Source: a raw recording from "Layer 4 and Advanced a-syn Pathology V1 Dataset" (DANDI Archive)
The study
Alpha-synuclein preformed fibrils, which seed Lewy-like aggregates, were injected into mouse primary visual cortex (V1), and neuronal calcium was imaged there in vivo: layer 4 at 3-6 months after injection, and other mice at an advanced stage.

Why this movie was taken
It is one of many runs, spontaneous or with visual stimulation, collected to follow activity as pathology develops. This is a spontaneous run at 6 months in a live Scnn1a-Cre:GCaMP8s mouse; whether it got fibrils or was a control is not stated. GCaMP8s, mainly in layer 4 excitatory neurons, brightens when they fire; it does not label aggregates. Left: two-photon fluorescence, fixed contrast. Right: same field, dF/F against each pixel's 30th percentile in this clip, 0% (black) to +80% (white); fine speckle is noise, embossed edges are motion. The excerpt is raw frames 56-655 of 3000, taken at 10 Hz, four averaged per frame (0.4 s), 0-59.6 s, so fast events are blurred. Frames were rigidly aligned (shift up to 1 px), downsized and smoothed; bleaching was not corrected. Scale is not recorded; orientation may be rotated or mirrored.

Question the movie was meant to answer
Which cells in this field change in calcium without a presented stimulus, when, and how are those changes arranged in space and time?

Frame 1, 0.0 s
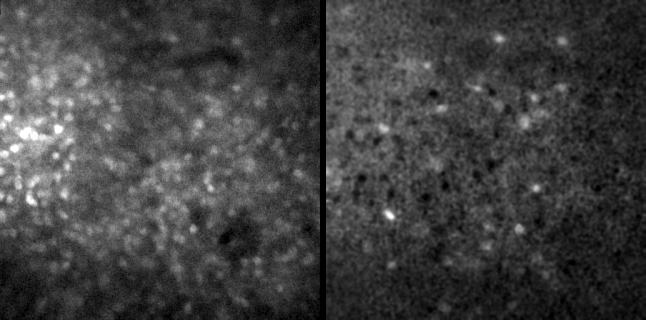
Layer 4 excitatory neurons in mouse V1 are the main cells here. They receive thalamic input and excite one another and the layers above, while local inhibitory neurons, largely unlabelled, restrain them. Spikes open voltage-gated calcium channels, and GCaMP8s brightens as it binds the incoming calcium, so a rise in dF/F reports firing indirectly. Without a presented stimulus, activity would come from recurrent circuitry, ongoing thalamic drive and arousal. The run asks which cells fire, and whether singly or together. In other models, alpha-synuclein fibrils cause spine loss [PMC5412764] and raise spontaneous cortical activity [PMC8643497], but aggregates are not visible here and this animal's treatment is unknown.

At this moment somatic activity is sparse and scattered: roughly a dozen soma-sized spots stand above their own baselines, among many neighbours that do not. The tissue between them is itself clearly raised, by about 20% overall and more around the brightly expressing group, probably because axons and dendrites in the neuropil carry calcium too. The group's somata rise in proportion less (about 18%) than the tissue around them (about 26%), so many look dark in dF/F; their high raw brightness probably reflects expression, resting calcium or uneven optics rather than firing now. Dark, elongated gaps are probably blood vessels, which absorb light and lack indicator.

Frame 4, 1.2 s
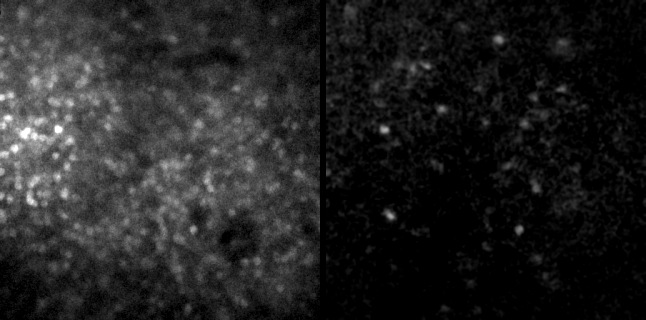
The diffuse calcium signal between the cell bodies collapses while a handful of neurons stay active. Through 0.8 s a haze of about 20% remains, strongest on the side of the brightly expressing group, then it falls to about 3% across almost the whole field within one 0.4 s step. Slow bleaching cannot explain so abrupt a fall. A shared bout of synaptic and axonal activity probably ended, letting pumps and exchangers clear calcium from the neuropil: GCaMP8s signals can halve in about 0.2 s, and transients are especially brief in axons and dendrites [PMC10060165]. The contrast of somata against their surroundings hardly changes as the background drops, which argues against a change in overall brightness or a large focal shift.

Several somata keep their elevation through the drop, so their signal is not simply the shared background; they probably fired recently or are still firing. Between the bright group and the upper vessel, a small patch with two or three soma-sized spots rises at 0.4 s and then fades, suggesting brief local co-activation. The dark spots merge into the fallen background, as expected of cells whose smaller fractional rise had only been outlined by raised neuropil.

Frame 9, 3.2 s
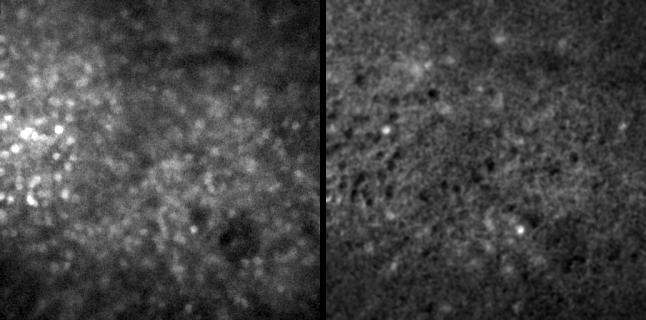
The diffuse signal between somata returns. It falls to its lowest at 2.0 s, partly recovers at 2.4 s, dips again, then jumps by about a quarter above baseline across nearly the whole field at 3.2 s, so the earlier collapse was one swing of a repeating fluctuation rather than the end of a single bout. Shared synaptic drive, perhaps with arousal or movement, could raise calcium in axons and dendrites together; in other V1 recordings the neuropil signal is coherent over at least 200 micrometres [PMC5519560]. The tissue shifts slightly at 3.2 s, giving the bright group an embossed look, but its somata keep their contrast, so the shift accompanies the rise rather than explaining it. Many somata in that group look dark in dF/F although their raw fluorescence rises at least as much as their surroundings, because the same added signal is divided by a higher baseline. They are not silenced.

Single cells follow their own timing. One soma in that group stays elevated throughout, probably by repeated firing; another fades away after 2.0 s. A cell at the group's outer edge flares at 2.4 s and is much dimmer by 2.8 s, like a brief burst.

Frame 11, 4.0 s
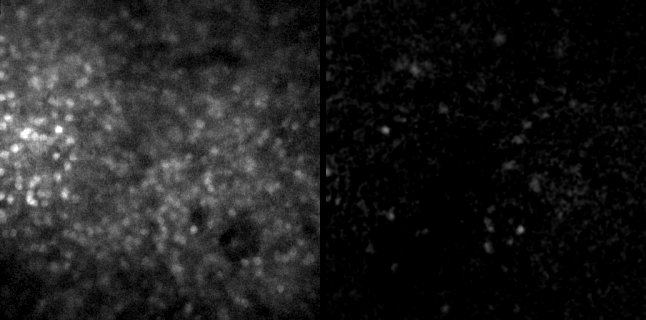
The shared calcium signal between the somata collapses again. It eases slightly at 3.6 s, then drops to baseline or below across most of the field by 4.0 s, leaving only faint, scattered elevation. Synchronous axons and dendrites falling quiet together could produce this, and GCaMP8s is fast enough to follow it. Somata stay equally sharp through the fall, so a focal change is not needed.

The embossed dark spots in the bright group weaken by 3.6 s, while the haze is still high, which ties the embossing to a brief tissue displacement at 3.2 s and not to silenced neurons.

The persistently active soma in that group, and one beside the large round vessel, remain above baseline but dim, consistent with continued or recent firing. The cell at the group's lower edge that had faded after 2.0 s brightens again at 3.6 s and is dimmer, though still raised, at 4.0 s, probably after renewed firing. A few neighbours near the round vessel and the patch near the upper vessel also outlast the haze.

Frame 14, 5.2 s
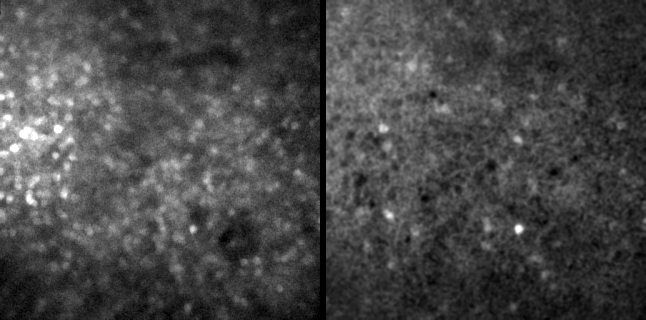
The shared calcium signal between the somata builds again, this time over about 1.2 s. It is faint at 4.4 s, clearer at 4.8 s, and strongest at 5.2 s toward the brightly expressing group and the tissue above it. Such a graded rise suits axons and dendrites being recruited by synaptic drive, perhaps with a change in arousal. A slight tissue shift accompanies the peak at 5.2 s, but the somata keep or gain contrast, so blurring by a focal shift does not explain the rise. Soma-sized dark spots reappear with the haze and hold position, as expected of brightly labelled cells whose fractional rise is smaller than their neighbours'.

The soma beside the round vessel brightens by 4.8 s, before the haze peaks, and then further, probably by renewed firing, and the cell at the bright group's lower edge brightens again from 4.4 s. A mid-field cell flares at 4.8 s and stays raised at 5.2 s, only slightly dimmer above its surroundings, so its activity outlasts one brief burst. The persistent soma in the bright group rises at 5.2 s, joined by a neighbour just below.

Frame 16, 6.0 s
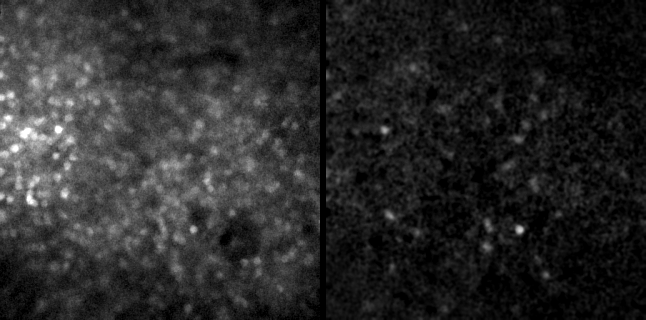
The shared calcium signal between the somata falls again, in two stages. By 5.6 s it has eased around the brightly expressing group but lingers across mid-field; by 6.0 s it is low almost everywhere, though still slightly raised. Troughs at 2.0 and 4.0 s and this new fall could come from slow, network-wide alternation of synaptic drive, but so few swings cannot establish a rhythm. As the haze goes, somata in the bright group and the round vessel keep the same outlines, only on a darker background, so the fall looks like calcium leaving the neuropil rather than a change of focal plane.

The persistent soma in the bright group and the one beside the round vessel again outlast the haze, though dimmer, consistent with continued or recent firing. The neighbour below the former has faded by 5.6 s, so its rise was brief. Two small spots near the round vessel and one beyond it stand out at 5.6 s and remain faintly at 6.0 s, probably local activity independent of the haze.

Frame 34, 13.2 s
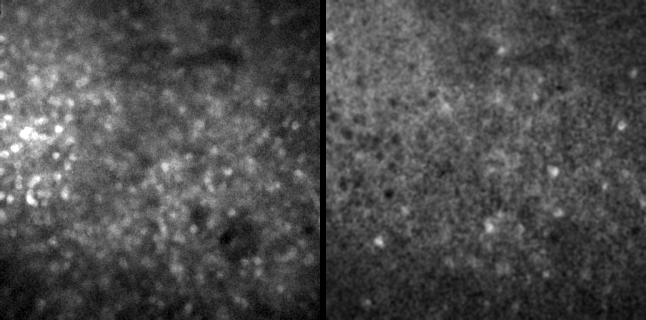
Different neurons now carry the isolated activity. The two persistent somata, in the brightly expressing group and beside the round vessel, are still elevated at 8.4 s but fade by 9.6 to 12.0 s and no longer stand out at 13.2 s, as if their repeated firing stopped and calcium was cleared. Meanwhile, several separated cells across mid-field, toward the far edge and below the bright group stand out at 13.2 s, and a soma in the patch near the round vessel brightens again.

The shared signal nearly vanishes at 8.4 s, returns at 9.6 s, wanes through 12.0 s, then jumps to its highest level so far at 13.2 s, about 30% above baseline. The added fluorescence is greatest where indicator is most abundant, around and above the bright group, but in proportion the rise is similar across the field, which suits neuropil drive shared by the whole area. Slightly embossed edges at 9.6 s show some movement then, while at 13.2 s somata stay sharp. The dark spots in the group are rounder at 13.2 s: those somata gain more fluorescence than their surroundings, but the gain is divided by a higher baseline.

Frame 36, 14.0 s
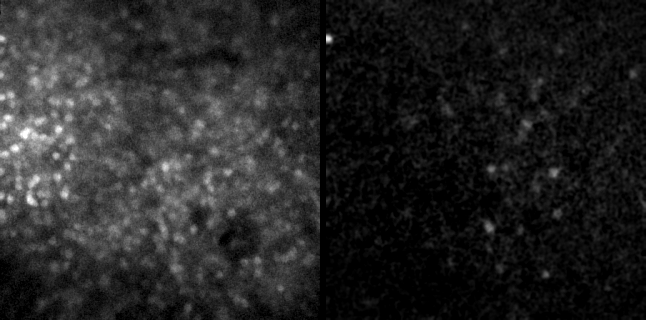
The shared calcium signal falls from its highest level so far almost to baseline across nearly the whole field. It drops in two steps, at 13.6 and 14.0 s, fading last around mid-field and the far side. This staged fall fits synaptic drive ending and calcium clearing from axons and dendrites. The tissue moves by less than 0.2 pixel and somata stay sharp, which argues against movement or a large focal shift. The dark spots in the bright group keep their places at 13.6 s and vanish with the haze, supporting a smaller fractional rise in those somata rather than silencing.

Individual neurons diverge. A soma at the field's edge, above the bright group, starts to brighten at 13.2 s, peaks sharply at 13.6 s and is still high at 14.0 s, probably from fresh firing. One mid-field spot strengthens at 13.6 s while the haze is falling, so it probably fired too, and another, already bright at 13.2 s, becomes clearer as the haze leaves. Several mid-field cells and one near the round vessel persist, while the cell below the bright group and one toward the far edge fade, like brief bursts ending.

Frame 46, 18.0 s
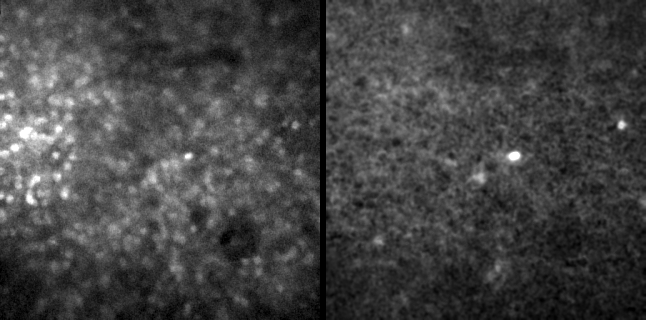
The network passes through a longer quiet spell, then one neuron fires strongly before the shared signal returns. After a small rebound at 14.4 s, the neuropil is at its lowest around the brightly expressing group by 15.2 s, and by 16.0 s the edge soma and the mid-field cells left from the last bout have mostly faded, as calcium is cleared. The shared signal stays weak for about 4 s, which weakens the earlier hint of a regular 2 s alternation.

A mid-field soma stands out at 16.8 s and is brighter at 17.2 and 18.0 s, evident in raw fluorescence too. A climb lasting over 1 s suggests repeated spiking, not one brief burst. A cell near the far edge is faint at first, then strong by 18.0 s.

The haze is faint at 16.4 to 17.2 s, fades at 17.6 s, then jumps to about 25% at 18.0 s in every part of the field within one 0.4 s step, with no visible spread from one side. Several small patches and the neighbour of the strong soma brighten with it. Somata in the group stay distinct, favouring synaptic recruitment over a large focal shift; a slight tissue shift at 16.4 s might accompany arousal.

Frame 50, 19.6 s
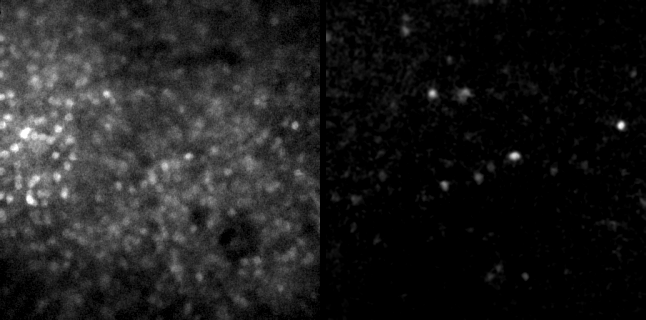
The shared bout ends, but neurons join it one after another, some only as it dies away. The cell just beside the strong mid-field soma flares at 18.4 to 18.8 s and is fading by 19.2 s. A soma between the bright group and the upper vessel appears at 18.8 s and peaks at 19.2 s, when a neighbour and another mid-field cell also come on. All three brighten while the haze is falling, so they are not merely unmasked and probably fired fresh spikes. Such staggered timing suits sparse firing in which shared drive brings different cells to threshold at different moments.

The haze holds through 18.8 s, drops first across mid-field and the far side, lingers above the bright group, and is near baseline by 19.6 s. At 14.0 s it lasted longest on the far side, so its decay has no fixed direction. The strong mid-field soma now dims, consistent with slowing fire and calcium clearance, while the far-edge cell stays high. The tissue shifts slightly at 18.4 and 19.2 s, but the cells brighten in raw fluorescence as compact spots, which movement alone would not produce.

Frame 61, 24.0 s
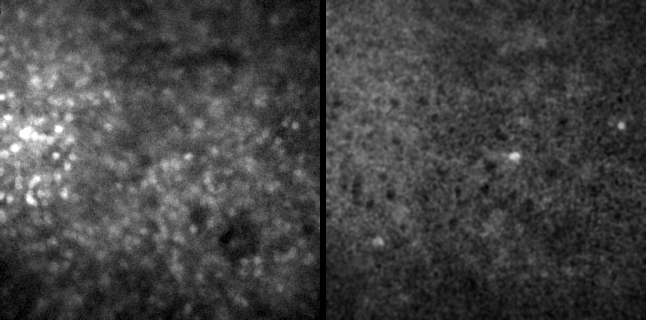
The shared neuropil calcium signal swings twice in quick succession, while the recently recruited neurons mostly run down. The pair between the bright group and the upper vessel fades from 19.6 to 21.6 s, and several mid-field cells do the same, consistent with firing stopping and calcium being cleared. The strong mid-field soma stays elevated throughout, so its earlier dimming did not mark the end of its activity; repeated spiking probably sustains it.

The haze rises by 22.4 s, falls below baseline at 23.2 and 23.6 s, then jumps within one 0.4 s step to about 25% across the field at 24.0 s, highest on the bright-group side. The pair and the far-edge cell brighten at 22.4 s and dim at 23.2 s. Fresh spikes are possible, but a shared rise added to residual calcium would look similar. At 24.0 s somata in the group keep their contrast and hold their places, so shared synaptic drive explains this latest rise better than a focal shift would; the far-edge cell also rebrightens, and a cell below the group stands out, suggesting local firing.

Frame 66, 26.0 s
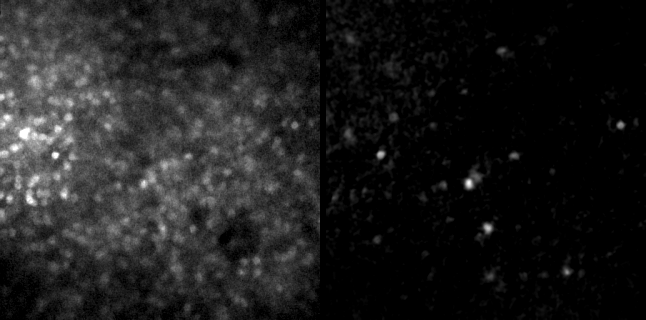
The shared bout recruits a succession of neurons, and they outlast its end. At 24.4 s cells by the upper vessel, in mid-field and below the round vessel brighten, with the far-edge cell. A soma in the brightly expressing group and one in the lower mid-field follow at 25.2 s, then a mid-field cell flares strongly at 25.6 s beside a diffuse patch already faintly raised at 24.8 s. That patch may be local neuropil or an out-of-focus neighbour. The late bright-group and mid-field cells also brighten in raw fluorescence, supporting fresh spiking. Their spread in space and time suits shared drive bringing different cells to threshold, rather than one synchronous burst or a clear travelling wave.

The neuropil signal dips at 24.8 s, partly rebounds on the bright-group side at 25.2 s, then collapses by 26.0 s. Embossed edges in the bright group at 24.4 s confirm movement then, but the late flares lack them. The long-active mid-field soma dims, probably as its firing slows.

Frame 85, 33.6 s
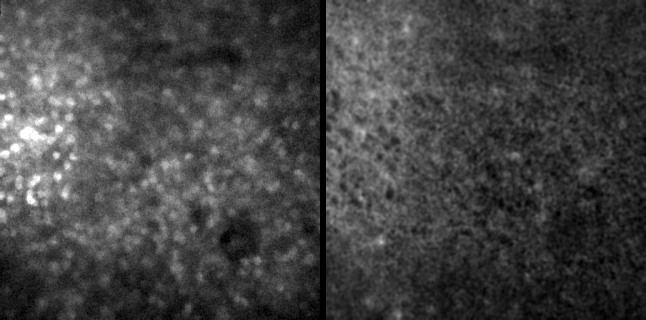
The network falls into its deepest lull so far, then a strong shared bout returns. The late flares fade in stages: the bright-group soma and far-edge cell weaken by 27.2 s, while two mid-field somata remain visible at 29.6 s. Several seconds of elevation is long for GCaMP8s after a single brief burst, so those two probably kept spiking. A modest rise in the neuropil signal at 28.4 s brings up cells by the upper vessel, and some still stand out at 29.6 s after it has gone, suggesting local firing. A second small rise follows at 30.0 to 30.4 s, when another mid-field cell flares briefly.

By 31.2 s almost no cell stands above baseline and the neuropil is about 14% below it, consistent with low firing and cleared calcium. Faint elevation on the far side at 32.0 to 32.8 s coincides with embossed edges, so movement may account for it. The shared signal then rises nearly everywhere at once at 33.2 s, and by 33.6 s is strong and highest above the bright group. Somata there keep their sharpness, so shared synaptic drive is more likely than a focal shift. A cell below the group stands out too, probably firing.

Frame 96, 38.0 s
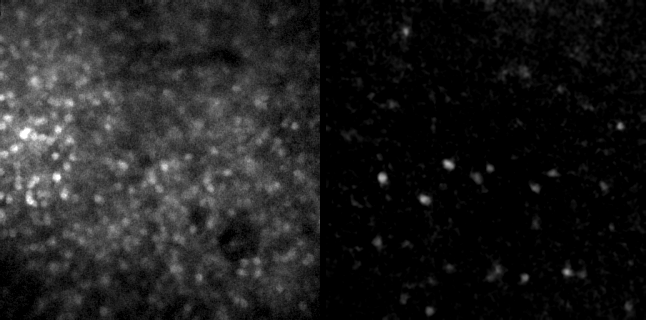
The shared bout brings on the clearest succession of active neurons so far, and they outlast it. The neuropil signal sags by 34.4 s, when one soma between the bright group and the upper vessel flares and then fades, probably a brief burst. As the haze rebounds at 35.2 s and holds, a soma near the field's edge above the bright group, the far-edge cell and a mid-field cluster brighten by 35.6 s. A bright-group soma and another mid-field cell follow at 36.4 s, then one between them and another below the round vessel by 37.2 s. Several also brighten in raw fluorescence, supporting fresh spiking.

By 38.0 s the neuropil has collapsed, but about a dozen scattered somata remain, mostly dimmer, consistent with slowing fire and calcium clearance. Their order follows no obvious wavefront, as if shared excitation brings different cells to threshold while inhibition keeps most silent. Embossed edges at 35.2 s show movement as the haze returns, and arousal may accompany it, but somata stay sharp and persist across frames, which movement does not explain.

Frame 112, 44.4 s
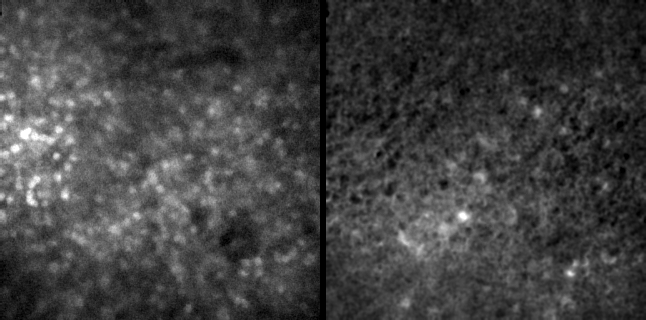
The network runs down into a lull nearly as deep as the one near 31 s, then a strong shared rise returns. The somata left from the last bout fade in stages through 39.2 and 40.0 s under a weak neuropil signal, as firing slows and calcium is cleared. One mid-field neuron goes against this, brightening at 40.0 s and still faintly visible at 41.2 s, probably a late burst. A brief shared rise at 41.6 to 42.0 s, strongest around and above the brightly expressing group, recruits few conspicuous somata, so shared drive does not always bring cells to strong firing. By 43.2 s almost nothing stands above baseline; uncorrected bleaching could deepen this slightly.

The signal climbs at 44.0 s and is raised nearly everywhere at 44.4 s. A compact lower mid-field soma is strongest and visible in raw fluorescence, so it probably fired, as may a cell below the round vessel. The diffuse, curved patches beside that soma could be active neuropil or cell bodies distorted by movement. Embossed texture around the bright group shows the tissue moving then, so part of this local pattern is mechanical, though the build-up over two frames suits synaptic drive as well.

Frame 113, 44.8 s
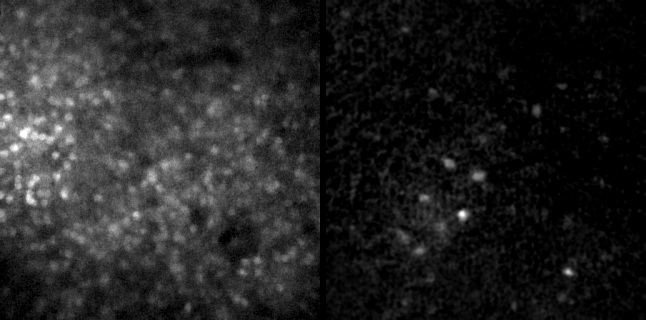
The shared signal collapses within one 0.4 s step, leaving a few active neurons, most of them in the lower mid-field. The fall reaches almost everywhere, including over the vessels, which also carry out-of-focus light from surrounding neuropil. Embossed texture persists in the brightly expressing group, because the tissue has now shifted the opposite way by nearly a pixel. Movement therefore spans both this frame and the last, but a shift of this size does not by itself explain a field-wide fall of about 20%, so shared synaptic drive probably ended as well.

The compact lower mid-field soma and the cell below the round vessel stay bright, so their rise was not just the haze and probably reflects recent or continuing spikes. Three nearby somata become clearer although their surroundings darken, including one barely visible before; fresh firing is likely, but the return shift could also restore the shape of cells already active. One crescent fills out into a soma, and part of the curved patch resolves into another, so those shapes were probably distorted cell bodies as much as neuropil. Their closeness could hint at shared local input, but with so few cells it could also be chance.

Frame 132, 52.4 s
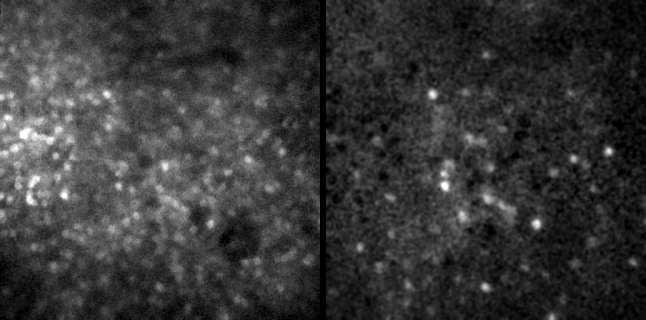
The network recruits other neurons in a shared bout and then keeps an unusually large set of them active. As the neuropil signal rebounds at 45.2 to 45.6 s, three neurons on the far side and one beside the round vessel brighten, in raw fluorescence too. The tissue moves again as the rebound starts, but by 46.0 s the neuropil is near baseline and these cells remain bright and compact, so they probably spiked in response to the bout and outlasted it. Far-side cells dim unevenly, while the vessel-side soma and the compact lower mid-field soma stay elevated through 52.4 s, too long for one brief burst, so repeated spiking probably sustains them. At the 46.8 s low some seven to ten somata stay up, against about one in the lulls near 31 and 43 s.

The neuropil swings up again at 47.6, 49.6 to 50.0 and 51.6 s. At 50.0 s more mid-field somata appear, and several remain, dimmer, at 51.2 s, favouring firing over haze alone. One mid-field soma rebrightens at 51.6 s and stays high at 52.4 s above its dimming neighbours, suggesting a fresh burst. An elongated patch near the vessel also strengthens, perhaps active neurites or blurred neighbouring cells.

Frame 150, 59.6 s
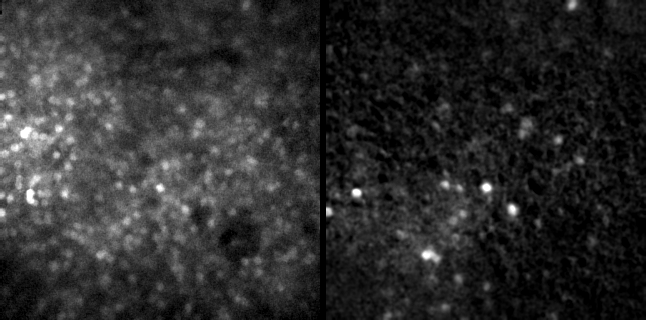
A shared bout recruits many neurons, the field then drops into a trough, and activity passes to a partly new set. At 54.0 to 54.4 s, with the neuropil signal raised, cells below the upper vessel, at the field's edge and across mid-field flare together. Neuropil is below baseline nearly everywhere from 54.8 to 56.0 s, yet many scattered somata remain, dimming in most cases as calcium clears; about ten stay up where earlier lulls left almost none. Quiet cells in the bright group look unchanged since the start, so a drift of the focal plane is an unlikely cause, and a lasting change in brain state is one possibility.

The vessel-side soma holds until about 56.4 s, then fades and is faint by 59.6 s, probably ending its sustained firing. A soma at the near end of the elongated patch brightens at 55.2 s, against the low background, so that patch was probably at least partly blurred neighbouring cells. A soma at the edge of the bright group flares at 57.6 s, a second near the patch's other end at 58.0 s, and a close-set pair or elongated cell below mid-field at 59.6 s, while neuropil is only modestly raised. Embossed texture from 57.2 s shows movement that distorts some outlines, but it would not produce such compact, lasting signals.

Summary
Layer 4 excitatory neurons receive thalamic and recurrent excitation, while inhibition keeps most of them quiet; GCaMP8s reports their firing indirectly, through calcium. In this unstimulated run, two patterns overlap. A shared signal between the somata swings by up to about 30% across most of the field, often within 0.4 s, with strong highs near 3, 5, 13, 18, 24-25, 33.6, 35.4, 44.4-45.4, 50 and 53-54 s and deep lows near 24, 26, 31, 43 and 55.6 s. Somata keep their contrast through most highs, so overall brightness or large focal shifts do not explain the signal; synaptic activity in axons and dendrites probably does. Small tissue shifts tend to accompany the highs, notably at 24.4, 35.2 and 44.4-45.2 s, perhaps as movement or arousal goes with them.

Against this, sparse neurons are recruited one after another and outlast the shared signal. Two somata are active early and fade after about 8.4 s. Others come on in succession at 18.0-19.2, 24.4-25.6 and 35.6-37.2 s. From the bout at 45.2-45.6 s, two to three times as many somata are active at a time as before, even in the lows.

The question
The movie answers this in large part. It shows which somata change: scattered cells, a small minority at any moment, mostly across mid-field, near the round vessel and toward the far edge, with fewer conspicuous rises inside the brightly expressing group, where a high baseline shrinks dF/F. About three quarters of clear onsets fall when the shared signal is more than 10% up, which is only about a third of the time, so cells are recruited mainly in shared bouts, but different ones each time and with staggered timing. Co-active cells are no closer together than chance and show no consistent wavefront. The shared signal spans the field with irregular spacing and no steady rhythm. Similar swings and coupling occur in two other runs of this mouse and one of another mouse, so they are not peculiar to this field. Spike timing within 0.4 s, arousal state and any effect of alpha-synuclein remain unanswered.

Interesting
1. Many neurons brighten late in shared bouts or as these decline (19.2, 25.6, 36.4-37.2 s). Shared excitation may bring cells to threshold at different moments, or inhibition may fade. I am moderately sure of the timing, unsure of the cause. Test: align full-rate, motion-corrected traces to neuropil over all 3000 frames, then image inhibitory neurons too.

2. After about 45 s more somata stay elevated for seconds, including the vessel-side soma from 45.2 to about 57 s. Repeated spiking, perhaps in a changed brain state, is likely; slow calcium clearance in stressed cells is possible. Elevation is clear, mechanism uncertain. Test: cell-attached recording during imaging with pupil and running measured, comparing fibril-injected and control mice, with post-hoc phospho-synuclein staining.

3. Somata in the bright group have high raw fluorescence but seldom large dF/F. Strong expression or uneven optics is most likely; raised resting calcium is possible. My confidence is low. Test: co-express a calcium-insensitive red protein, measure resting calcium by lifetime imaging, and check nuclear filling.

